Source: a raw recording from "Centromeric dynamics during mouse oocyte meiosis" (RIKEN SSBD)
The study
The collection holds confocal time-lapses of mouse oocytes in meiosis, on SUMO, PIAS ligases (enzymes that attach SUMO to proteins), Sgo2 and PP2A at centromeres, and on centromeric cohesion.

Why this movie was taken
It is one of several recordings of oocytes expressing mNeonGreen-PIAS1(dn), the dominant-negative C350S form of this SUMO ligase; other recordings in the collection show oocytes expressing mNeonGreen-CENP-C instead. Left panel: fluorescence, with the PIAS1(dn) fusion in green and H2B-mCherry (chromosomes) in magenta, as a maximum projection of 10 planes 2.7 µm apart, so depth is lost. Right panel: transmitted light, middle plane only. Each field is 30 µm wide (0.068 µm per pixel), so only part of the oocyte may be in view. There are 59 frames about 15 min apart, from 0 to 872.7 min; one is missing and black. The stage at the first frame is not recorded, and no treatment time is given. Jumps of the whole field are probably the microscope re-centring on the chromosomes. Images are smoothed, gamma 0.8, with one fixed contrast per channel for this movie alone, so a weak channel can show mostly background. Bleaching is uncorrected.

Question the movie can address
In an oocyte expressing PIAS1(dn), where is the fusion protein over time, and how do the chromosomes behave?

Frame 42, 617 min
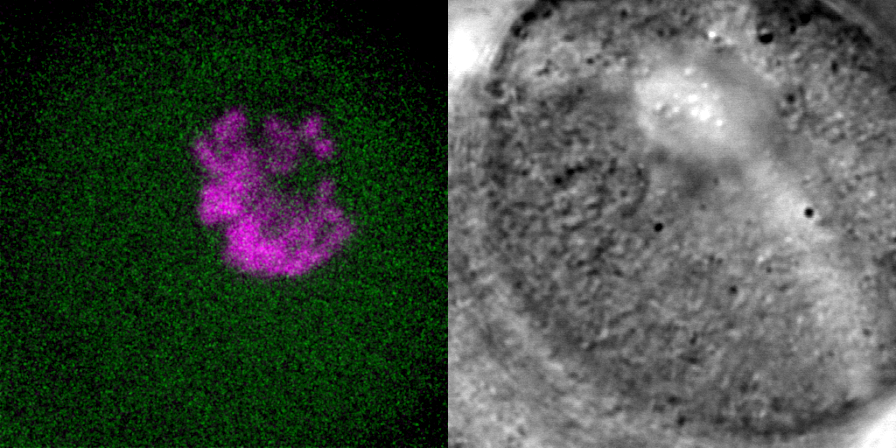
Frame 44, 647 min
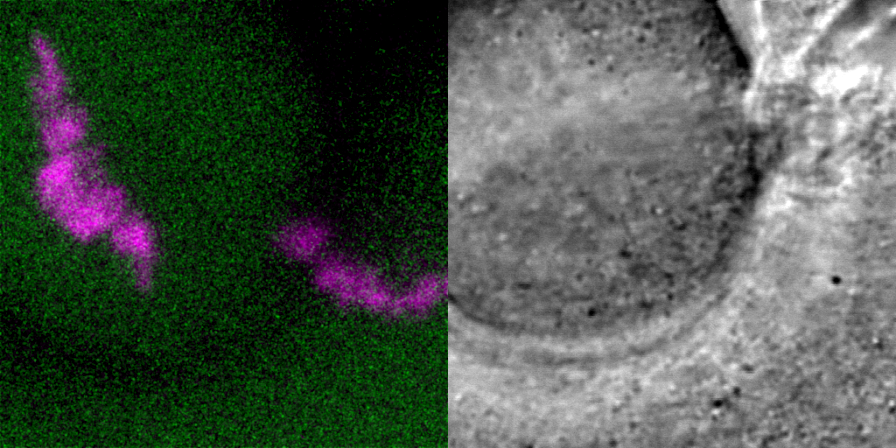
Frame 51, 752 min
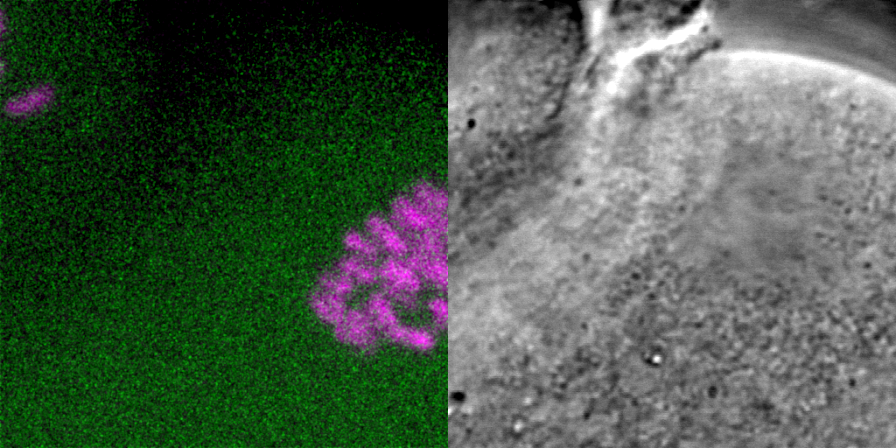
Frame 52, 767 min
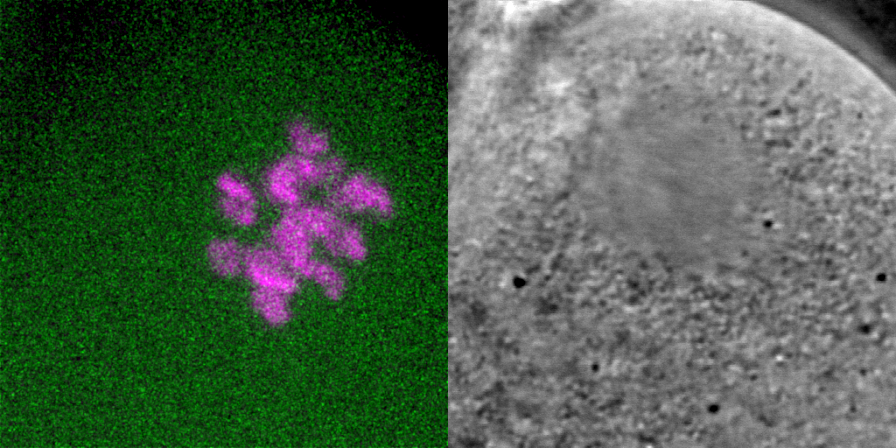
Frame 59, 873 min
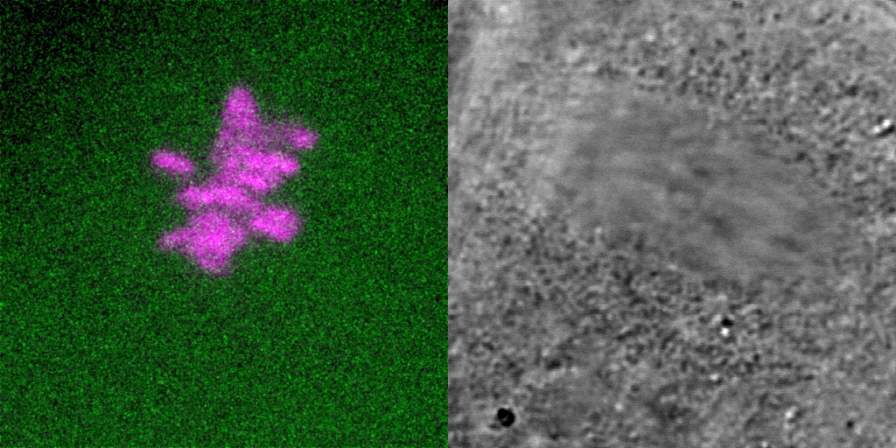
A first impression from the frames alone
Meiosis II chromosomes leave the equator again after an initially compact band. Seen: the H2B band is most compact around 797 min. From 813 min single bodies project or lie free on the poleward side, and one is clearly detached at 873 min. The streaked, granule-poor spindle zone stays well formed, so spindle collapse is not evident. Known: in normal mouse oocytes meiosis II congression is usually finished and stable by this time after anaphase I. Inference: either dyads are losing stable attachment, or some bodies are single chromatids freed by weakened centromeric cohesion. The second would link a SUMO ligase mutant to the Sgo2-PP2A protection studied in this collection. One oocyte, no control here, and phototoxicity over 14 h all limit the claim.

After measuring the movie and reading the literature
Egg chromosomes gather late, then slip out again
In one mouse egg carrying a blocked form of the SUMO-attaching enzyme PIAS1, the chromosomes of the second meiotic division gathered into a band for only two time points, and then one or two moved out of it again although the spindle was still there; why they did so was not tested.

The decisive tests cannot be run here: no centromere is labelled, cohesion is not read out, and only one control oocyte is usable. Cause and mechanism are untested.

What is seen concerns one oocyte. A normal mouse oocyte takes about 40 min from anaphase I to interkinesis, 40 min of interkinesis and 70 min of congression, then holds stable attachments (PMC6680117). Here homologs separate between 557 and 572 min, and the chromosomes form their tightest band only at about 782-797 min. They then spread again: the H2B spread across the band rises from 1.70-1.75 to 2.47 µm at frame 58 and falls to 2.03 at the end. A separate body is segmented in 3 of 5 frames (55, 58, 59); at 59 this depends on threshold. Frame 52 was already open, so this is a brief compact interval rather than a settled plate breaking up, and bodies stray to both sides.

Could the projection have made it? In part. The apparent spindle shortens from 22-24 to 17-19 µm at frames 57-58, so tilt may widen the band there. It does not explain the body at frame 55, when the spindle looks longest, and hardly that at 59.

Whether the strays are dyads or single chromatids stays open. They carry 4.5-5.8% of the H2B where separable, near the 5% mean for one dyad of 20. But separated bodies in calibration frames scatter from about 2 to over 9%, and overlap inflates a free body's share. Dyads are favoured only weakly, and counting bodies failed.

The detachment did not repeat: 0 of 2 other scorable PIAS1(dn) oocytes show it. L9 loosens and tightens again; L35 stays tight. Late compaction repeats better: about 215, 270 and 330 min after anaphase I in 3 of 3, against no more than 120 min in control L3. L3 shows no detached body, but its width also varies, up to 1.89 µm, and only three of its frames are uncut by the field edge. Ordinary variation or light damage cannot be excluded.

The best account is late, unstable alignment of mostly intact dyads (about 50%), with freed chromatids the leading rival (about 30%). The link from PIAS to centromeric cohesion is not new: PMC12436617, the nearest paper opened, credits it to Ding et al. 2018, almost certainly the source. Chromatids leaving the metaphase II plate are also described under Aurora B/C inhibition (PMC11442388). What remains as possibly new is one oocyte with brief, reversible alignment on an intact spindle.

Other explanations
1. Single chromatids freed by weakened centromeric cohesion: about 30%. For: PIAS is reported to be needed for pericentromeric cohesin maintenance after anaphase I (Ding et al. 2018 as cited in PMC12436617), and single chromatids are the majority of first misaligned objects in metaphase II under Aurora B/C inhibition (PMC11442388). Against: stray bodies carry about 5% of H2B, where an average chromatid would carry 2.5%; but the calibration spread means this leans against the rival without excluding it.

2. Spindle tilt or rotation widening the projected band: about 10% as main cause. For: shorter apparent spindle at 57-58, axis turning from about 32 to about 15 degrees. Against: the stray body at 55 with the longest spindle, and at 59.

3. Phototoxicity, culture or ordinary variation: about 10% as sole cause. For: no detachment in L9 or L35, control L3 also loosens (1.63 to 1.89 in uncut frames), 14 h of imaging. Against: L35 stays tight for its last eight frames. Three clean frames from one control cannot exclude it.

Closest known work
Nearest opened: PMC12436617 (passages read). Same: states the SUMO/PIAS role in cohesin maintenance after anaphase I, and finds single chromatids when separase inhibition fails. Differs: another perturbation.

Ding et al. 2018, probable source (no PMC id found, not opened; known only through PMC12436617). Same: topic, system and ligase. Differs: unknown whether late return to misalignment is reported.

PMC11442388 (passages read). Same: chromosomes, preferentially single chromatids, leave the metaphase II plate in live mouse oocytes. Differs: haspin or Aurora B/C inhibitors, centromeres labelled.

PMC6680117 (passages read). Normal reference: meiosis II congression 70 ± 20 min, attachments then stable, maximum distance from the equator 1.9 ± 0.6 µm. Differs: no SUMO perturbation; 3D centromeres rather than projected chromatin.

PMC8013787 (passages read): Rec8 protection background; no SUMO statement in them.
PMC5222697 (search opening only). Same: PIAS/SUMO promotes oocyte chromosome congression. Differs: C. elegans ring complex.

Left as possibly new: only the late, reversible alignment on an intact spindle, in one oocyte.

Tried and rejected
Counting bodies by Laplacian-of-Gaussian peaks to tell 20 dyads from up to 40 chromatids: rejected, since meiosis I frames with 20 expected bivalents gave 32-51. H2B share as a dyad/chromatid test: kept only as a weak lean, because calibration bodies scatter widely. Fusion signal on the stray bodies: no chromosomal pattern by eye in the late frames. CENP-C L17 as a meiosis II control: no anaphase I seen. L32: set partly out of field. L3 frames 33-35 as control widths: cut by the left edge, so not relied on. PCA axis checked against the transmitted-light spindle axis: same trend.

